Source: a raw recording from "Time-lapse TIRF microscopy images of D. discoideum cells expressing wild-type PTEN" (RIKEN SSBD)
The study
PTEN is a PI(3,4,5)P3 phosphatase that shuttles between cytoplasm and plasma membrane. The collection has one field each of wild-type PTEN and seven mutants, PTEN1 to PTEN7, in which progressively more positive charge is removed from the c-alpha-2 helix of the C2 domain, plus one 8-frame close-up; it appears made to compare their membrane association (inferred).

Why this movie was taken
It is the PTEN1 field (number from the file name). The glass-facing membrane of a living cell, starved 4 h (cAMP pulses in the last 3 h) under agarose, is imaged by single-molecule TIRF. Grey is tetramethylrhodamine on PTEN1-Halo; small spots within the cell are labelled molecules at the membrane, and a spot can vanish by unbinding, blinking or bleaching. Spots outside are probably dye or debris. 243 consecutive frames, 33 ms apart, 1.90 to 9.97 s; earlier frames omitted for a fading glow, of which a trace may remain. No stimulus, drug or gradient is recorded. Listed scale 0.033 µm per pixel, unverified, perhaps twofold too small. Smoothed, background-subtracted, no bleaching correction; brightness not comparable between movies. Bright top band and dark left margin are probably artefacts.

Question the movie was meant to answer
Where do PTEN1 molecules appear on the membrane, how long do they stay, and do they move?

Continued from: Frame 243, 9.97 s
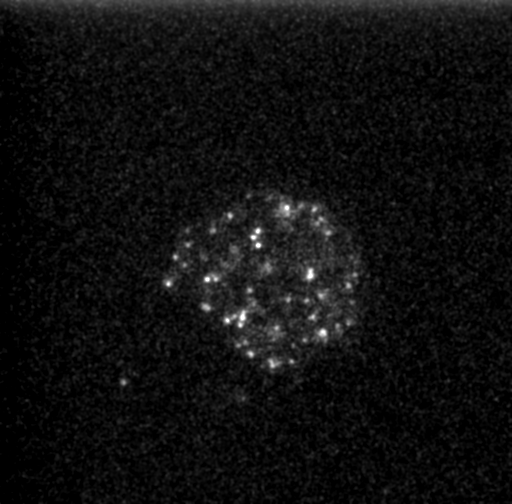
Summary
PTEN removes the 3-phosphate of PIP3 but must leave the cytoplasm and dock on the membrane to do so. In this cell, PTEN1, the first of the charge-reduction mutants, still docks across the footprint from 1.90 to 9.97 s, with about 60 resolved spots per frame and no net decline. Many visits are brief: a left-centre pair lit up at 3.60 s and was gone by 3.67 s, and half of the new arrivals tracked for at least three frames lasted about 0.2 s or less. A minority stayed far longer. One left-centre molecule held from about 4.2 to 5.1 s, one in the upper centre from 8.24 to 9.9 s, and another there, continuous since 1.90 s, for the whole 8 s if it is a single molecule. Arrivals kept the membrane populated, probably from a cytoplasmic pool, as in the bursts near 7.07 and 8.64 s, both of which mostly dispersed within about 0.3 s. Resolved molecules crept slowly, while haze probably includes faster ones. The outline changed little, apart from the left bay, and no PTEN-free front formed. PTEN1 was, however, unevenly spread, so weak polarity is not excluded.

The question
Partly answered. Where: interior and margins alike, but resolved spots are about one and a half times as dense near the margin as in the interior, and densest on the lower-right flank throughout; tighter contact with the glass could contribute. How long: visible stays run from under 0.1 s to 1.7 s with both ends seen, and up to the full 8 s at a few sites. About a tenth of arrivals tracked for at least three frames lasted over 1 s. These are not true binding times, because overlap and blinking distort them (a spot lost at 7.24 s returned at 7.27 s). Bleaching alone probably does not explain the brief visits: in other work on PTEN with this dye it ran at about 0.1 per second (PMC3542079), and PTEN's release had three components (PMC6203803). Movement: most resolved molecules creep about a spot width in half a second or more, but fast ones would blur. In the wild-type movie, tracked the same way, arrivals lasted somewhat longer (median about 0.3 s); in the PTEN5 movie they were shorter, with 2% or fewer over 1 s. One cell each, so this only suggests that charge loss weakens the hold.

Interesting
1. PTEN1 signal stays at a few fixed places: one near the centre is lit in almost every frame within about a spot width, and one at the lower margin fades near 5.3 s and is back at the same place by about 6.6 s. These could be preferred docking sites. Dye on glass is possible, although outside the cell, over about seven times the area, only one comparably fixed spot was found, and it was steadier. Low confidence. Test: image cells given dye but lacking Halo.

2. Haze gave way to discrete spots at 4.00–4.27 s and at the upper edge by 9.90 s. PTEN1 may switch from fast to slow membrane states, as reported for PTEN in other work (PMC3542079). Low to moderate confidence, since new arrivals look alike. Test: stroboscopic shorter exposures with two-state tracking.

3. Spots appeared at the left bay and in its notch at 8.64 and 9.37 s. PTEN1 may load onto membrane newly touching the glass, or contact may simply bring it into the TIRF field. Low confidence. Test: image a membrane marker in a second colour and normalise to it.

